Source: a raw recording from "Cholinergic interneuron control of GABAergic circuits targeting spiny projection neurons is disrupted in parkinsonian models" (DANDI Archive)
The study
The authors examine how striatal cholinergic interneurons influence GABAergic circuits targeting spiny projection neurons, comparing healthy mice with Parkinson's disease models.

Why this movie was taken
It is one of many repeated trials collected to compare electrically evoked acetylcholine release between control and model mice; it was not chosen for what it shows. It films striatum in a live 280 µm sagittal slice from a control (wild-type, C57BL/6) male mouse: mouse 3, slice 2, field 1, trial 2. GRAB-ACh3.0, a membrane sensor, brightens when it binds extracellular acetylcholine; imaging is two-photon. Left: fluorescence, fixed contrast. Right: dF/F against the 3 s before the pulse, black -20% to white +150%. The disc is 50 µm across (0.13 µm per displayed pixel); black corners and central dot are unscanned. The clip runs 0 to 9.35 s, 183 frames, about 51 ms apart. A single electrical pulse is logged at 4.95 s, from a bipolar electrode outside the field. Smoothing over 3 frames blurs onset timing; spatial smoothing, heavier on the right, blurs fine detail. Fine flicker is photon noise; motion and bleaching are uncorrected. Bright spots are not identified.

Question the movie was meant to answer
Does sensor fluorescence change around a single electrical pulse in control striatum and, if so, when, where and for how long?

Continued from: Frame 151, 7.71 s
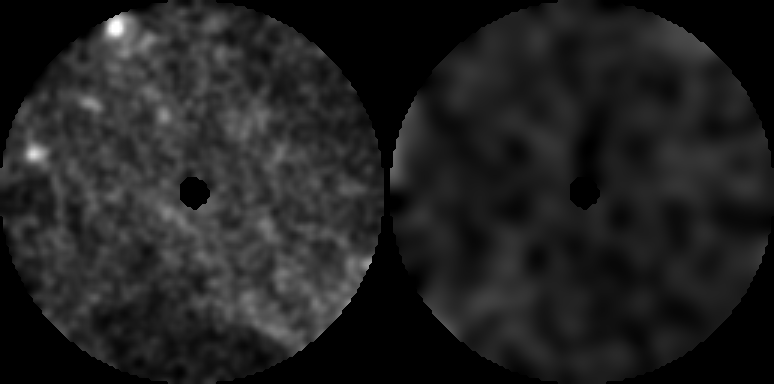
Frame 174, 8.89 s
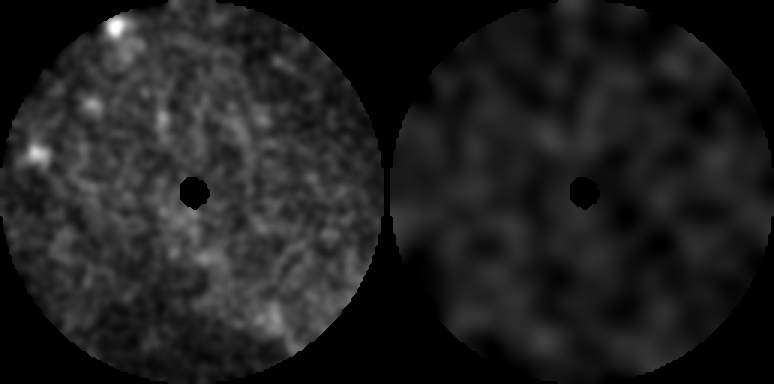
The striatal neuropil stays at rest to almost 4 s after the pulse, with no rebound of acetylcholine release. Averaged over the field, GRAB-ACh3.0 now sits about 1.5% below its reference. That continues the slow decline present since the start of the clip, so slight bleaching explains it better than a pause in cholinergic interneuron firing. Most patches change place between the sampled moments. The marginal patch I flagged at 7.71 s has gone by 7.91 s, so it was probably noise. Synchronised firing of cholinergic interneurons is therefore unlikely here, though scattered spontaneous release could still be hidden.

A faint rise recurs at the margin near the second brightest spot from about 8.12 s, but it shifts and stays very weak. It lies beside the rounded dark area, where dim baseline or slight tissue movement could exaggerate dF/F, so it is poor evidence for local release. That dark area shows a partial rim again at 8.48-8.68 s, which modestly supports a fixed soma or fibre bundle bordered by sensor-bearing membrane.

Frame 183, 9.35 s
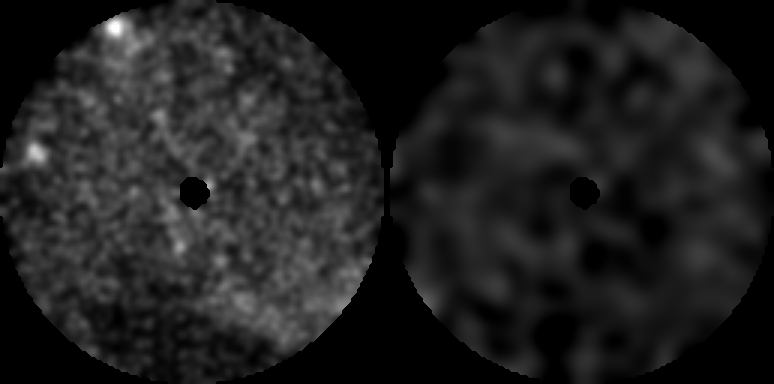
The striatal neuropil remains at rest to the end of the clip, 4.4 s after the pulse, with no further acetylcholine release and no undershoot beyond the slight bleaching-like decline. GRAB-ACh3.0 stays near 0% dF/F. A faint patch between the centre and the margin, opposite the second brightest spot, strengthens by 9.25 s but breaks up by 9.35 s, so it is probably noise. The coarser mottling at 9.35 s may only mean that the last frame has fewer neighbours to be smoothed with. The small spot between the two brightest ones fades there too, without a dF/F change.

Over the whole trial, the pulse was followed by one large field-wide acetylcholine transient, which peaked within about 0.1 s, halved in the centre by about 0.2 s and fell below a tenth of its peak by 0.75 s. A weak hump 0.8-1 s after the pulse then delayed the return to baseline to about 1.5 s. Synchronous release from many cholinergic axons, then hydrolysis and sensor unbinding, probably explains the main transient; the hump may be slight renewed firing. Without blockers, this trial cannot separate direct from indirect axon recruitment, or clearance from sensor kinetics.

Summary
Cholinergic interneurons supply striatal neuropil with acetylcholine through dense, intermingled axons, and acetylcholinesterase normally clears it quickly. From 0 to 4.83 s GRAB-ACh3.0 showed no acetylcholine transient; a 5% start-up brightening also affected poorly responsive areas, and steady tone or scattered firing could be hidden. Around the pulse logged at 4.95 s, the sensor brightened across the neuropil: about 25% dF/F centrally at 4.88 s, 80-90% at 4.93 s and 100-120% at 4.98 s. Many axons probably released almost together. The centre was falling by 5.03 s while the margins still rose to about the same level. Other control fields show the same centre-first order, as scan timing would produce. Central signal fell to about 60% by 5.14 s, just under 40% by 5.24 s and 12% by 5.55 s, a decay of 200-250 ms. Instead of finishing smoothly, the signal rose again from nearly 8% at 5.70 s to 9-10% near 5.8 s, then reached baseline by about 6.5 s. No further release was resolvable up to 9.35 s, only a bleaching-like decline of a percent or two.

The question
Yes. Sensor fluorescence rose strongly once, around the pulse, across nearly the whole field. The movie answers this clearly for occurrence, extent and approximate duration, partly for exact timing and fine location. The frames from 4.88 to 5.03 s show the rise and peak; those from 5.09 to 5.70 s show the decay. Central signal halved about 0.2 s after the pulse and was below a tenth of its peak by 0.75 s, but a weak field-wide hump at 0.8-1 s delayed full recovery to about 1.5 s. The 4.88 s brightening precedes the logged pulse by no more than the smoothing would spread it, so true latency is unresolved. The brightest spots responded least and the large dim region somewhat less than its surroundings; no release hotspot was established. One trial without blockers cannot prove the mechanism or say anything about Parkinson's models.

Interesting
1. Acetylcholine signal rose and fell almost together across 50 µm, without a lasting hotspot. In other sagittal slices, electrical recruitment of cholinergic neuropil falls off over about 200 µm (PMC10611775), so a field this small could be driven nearly as a unit, although smoothing hides small sites. Confidence: high in the broad response, low in uniform release. Test: weaker stimulation, faster scanning and repeated trials, with TTX and nicotinic or glutamate blockers to separate direct from indirect recruitment.

2. A small second signal followed the main decay, 0.8-1 s after the pulse. It exceeded the extrapolated decay by 5-6% across the field and was largest where the evoked response was large. Two other fields from this mouse show no such hump, so it is not a fixed part of the response; rebound firing or a chance spontaneous volley are possible. Confidence: high that the signal exceeds the decay, moderate that it is fresh release, low in cause. Test: repeated trials in this field with interneuron recordings, and a nicotinic blocker to interrupt polysynaptic inhibition between them.

3. The main decay took 200-250 ms. In other striatal slices, a drug that inhibits acetylcholinesterase prolongs this sensor's single-pulse signal without changing its peak (PMC13449880), so hydrolysis probably helps set the pace, though sensor unbinding may also limit it. Confidence: moderate in the time course, low in the limiting step. Test: graded acetylcholinesterase inhibition, and brief acetylcholine puffs to measure sensor kinetics.

4. The large dim region rose by roughly three quarters as much as its surroundings, relative to baseline, and the brightest peripheral spots hardly rose. A soma or fibre bundle, and autofluorescent or internalised material, are possible. Confidence: high for the spots, moderate for the dim region, low in identity. Test: saturating acetylcholine, spectral imaging and post hoc staining.

